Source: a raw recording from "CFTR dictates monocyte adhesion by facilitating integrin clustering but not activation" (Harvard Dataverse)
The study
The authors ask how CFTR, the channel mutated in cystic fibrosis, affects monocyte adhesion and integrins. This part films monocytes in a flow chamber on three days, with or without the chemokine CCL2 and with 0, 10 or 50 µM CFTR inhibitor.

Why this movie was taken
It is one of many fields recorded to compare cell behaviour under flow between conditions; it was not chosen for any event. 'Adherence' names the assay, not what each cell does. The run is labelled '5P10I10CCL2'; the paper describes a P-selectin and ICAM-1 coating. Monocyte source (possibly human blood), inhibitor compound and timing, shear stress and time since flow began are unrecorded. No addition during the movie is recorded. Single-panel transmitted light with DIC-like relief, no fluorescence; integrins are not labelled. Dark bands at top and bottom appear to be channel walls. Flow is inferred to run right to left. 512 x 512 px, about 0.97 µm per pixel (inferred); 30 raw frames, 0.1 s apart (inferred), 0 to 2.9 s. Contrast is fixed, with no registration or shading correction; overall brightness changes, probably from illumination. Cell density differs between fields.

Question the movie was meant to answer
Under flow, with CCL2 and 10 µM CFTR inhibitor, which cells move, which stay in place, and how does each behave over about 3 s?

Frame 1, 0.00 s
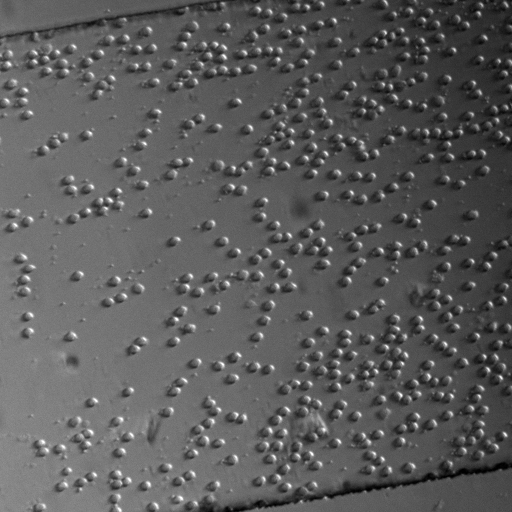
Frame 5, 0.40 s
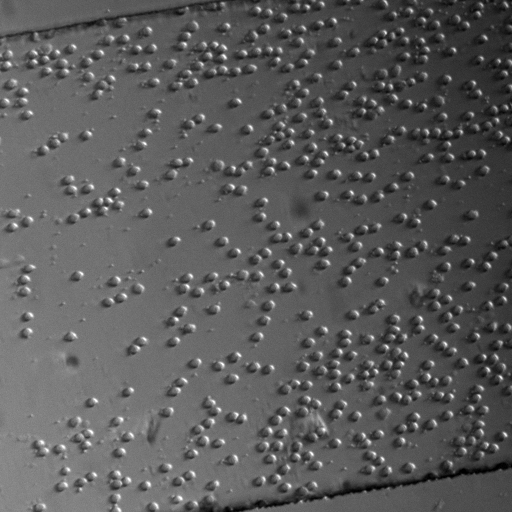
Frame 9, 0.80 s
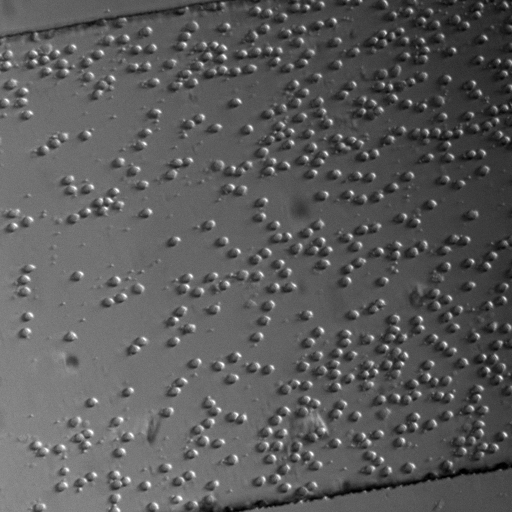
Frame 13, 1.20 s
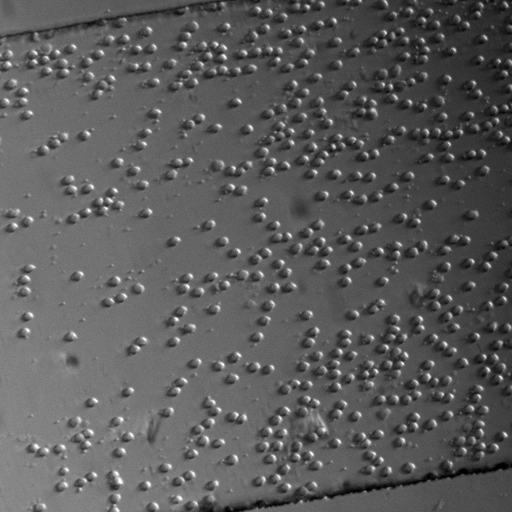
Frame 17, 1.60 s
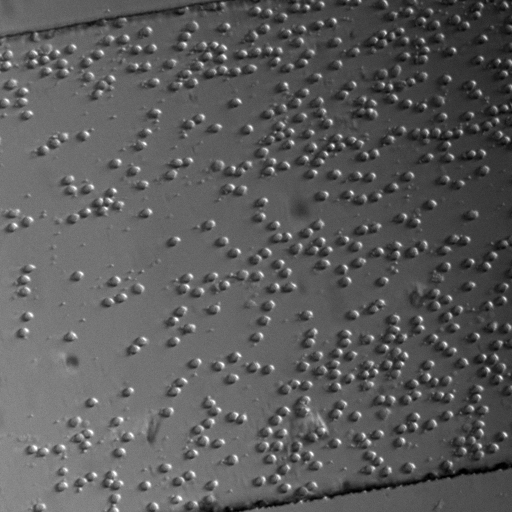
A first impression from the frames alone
A rolling monocyte leaves one held neighbour, creeps to the next, pauses, then pivots around it. The notes record only the roughly 11 µm shift around a neighbour at 2.40 s. Followed through the close-ups, the same cell seems to start against its upstream neighbour, creep about 10 µm along the row over some 2 s, and rest against the downstream resident at about 2.0-2.3 s. It then swings to that resident's lower-wall side within about 0.1 s and stays in contact. The last move is mainly across the flow, so drag alone does not explain it; the resident acts as an obstacle or adhesive pivot. The resident hardly moves. Pivoting while in contact suggests either cell-cell adhesion (PSGL-1/L-selectin or platelet bridges) or deflection of a loosely bound cell by the disturbed flow. The mechanism is inference.

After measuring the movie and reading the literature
Rolling monocyte slips around a held neighbour
In one movie, a slowly rolling white blood cell runs into a stuck cell, edges sideways for about half a second, then slips past in a tenth of a second and slows on its downstream side; the path fits flow around an obstacle, but whether the two cells also stick to each other was not tested.

The mechanism here is untested: no bond, ligand, blockade, shear or height information exists. What can be checked is the path of one cell.

The first reader described a monocyte that leaves one held neighbour, creeps to the next, rests, then pivots around it mainly across the flow. The cell and the order of events are real; the direction claim is not supported. With both neighbours subtracted, one mover is followed through all 30 frames. It starts 10.2 px from the upstream neighbour, creeps about 7.5 px downstream by frame 17, and meets the resident. It does not fully rest: it edges sideways, its angle around the resident rising from 11 to 21 degrees by frame 23. Between frames 24 and 25 it moves about 11 px downstream and only 1-4 px across, depending on axis and fit. The angle sweeps about 90 degrees because the cell passes a round obstacle. It then slows beside the resident's lee side, at 9.3 px. The resident moves no more than 0.3 px.

Drag can account for the step: one other cell in this movie, when released, covered about 35 px in 0.2 s, though it too had been beside a neighbour.

Comparable passes were seen by eye in 3 of 5 other movies. Only the one in field 8 was tracked: a cell stops at a resident, goes round from 29 to 147 degrees, then rolls away. One is in a vehicle field, so CCL2 and inhibitor are not required; rates were not compared.

The results are not all on one side. Of 5 events viewed, 3 end in contact and 2 leave. Movers near residents were slower than others in 3 of 5 movies, but not in this one. In this movie large single-frame steps were relatively commoner near residents, though linking errors are likely there. No test for chance contact was run.

I favour, at about 65%, a rolling cell blocked by a held cell, slipping off the stagnation line, released as floor bonds give way, and re-tethering behind it. A cell-cell bond (about 22%) remains possible and could act together with this. An off-centre membrane tether, known to make neutrophils jump and swing (PMC4928115), is about 12%.

The event is visible in raw frames, so processing did not create it, but projection cannot separate touching from partial overlap, and the fast step fills one frame interval. Nearest opened paper: tumour cells colliding with a held neutrophil and arresting downstream (PMC3281875). What is left as new is one sub-second path of a rolling monocyte past another. The source paper could not be opened.

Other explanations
(1) Cell-cell adhesive pivot (PSGL-1/L-selectin or platelet bridge), about 22%; may act together with obstacle flow. For: distance stays 7.5-9.6 px through the swing; 3 of 5 viewed events end in contact; slower near residents in 3 of 5 movies. Against: 2 of 5 leave, incl. the only tracked repeat. Needed test: L-selectin/PSGL-1 blockade with faster imaging; cannot be run here.
(2) Swing on an off-centre membrane tether to the floor, neighbour incidental, about 12%. For: tether breaks give forward jumps and sideways swings in rolling neutrophils (PMC4928115). Against: the path hugs the resident; no tether is resolved. Needed test: membrane label.
(3) Two cells mistaken for one, or smudge artefact, about 1%: continuous background-subtracted track, no cell gained or lost, static smudge.

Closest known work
Nearest: PMC3281875 (opened, passages read): melanoma cells collide with an adherent neutrophil, form transient aggregates and arrest downstream, with lower drag near the held cell. Same: collision with a held leukocyte, then slowing downstream. Differs: tumour cells arriving free, on endothelium.
PMC4928115 (opened, passages read): rolling neutrophils on P-selectin jump forward when a tether breaks and pivot about off-centre tethers. Same: slow phase then jump with sideways shift. Differs: no neighbour, tethers imaged.
PMC13685610 (opened, passages read): background on rolling and arrest.
Left as new: only the sub-second path of one rolling monocyte past another in this assay. Papers on secondary tethering, cell strings and multiparticle adhesive dynamics are leads from memory; searches did not return them.

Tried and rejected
Other moving clusters were inspected while locating the event. The simple template track was biased by overlap and replaced by background-subtracted fits. The automatic list found 9 candidate passes in 4 of 6 movies (7 labelled 'leaves', 2 'stays'), but most were not viewed, 'leaves' can mean a broken link, and it missed this event. Single-frame steps over 4 px: in this movie 4 near residents (in 146 contact frames) against 1 away (in 376 free frames), which speaks against the jump being just an ordinary isolated rolling step; in field 3, 12 against 15 (301 and 567 frames). Two of the four had headings of -50 and -62 deg, probably link errors, and the 14 px link limit drops faster moves, so nothing is built on it. No chance-contact null and no rate comparison between conditions was run; the call budget was exhausted.

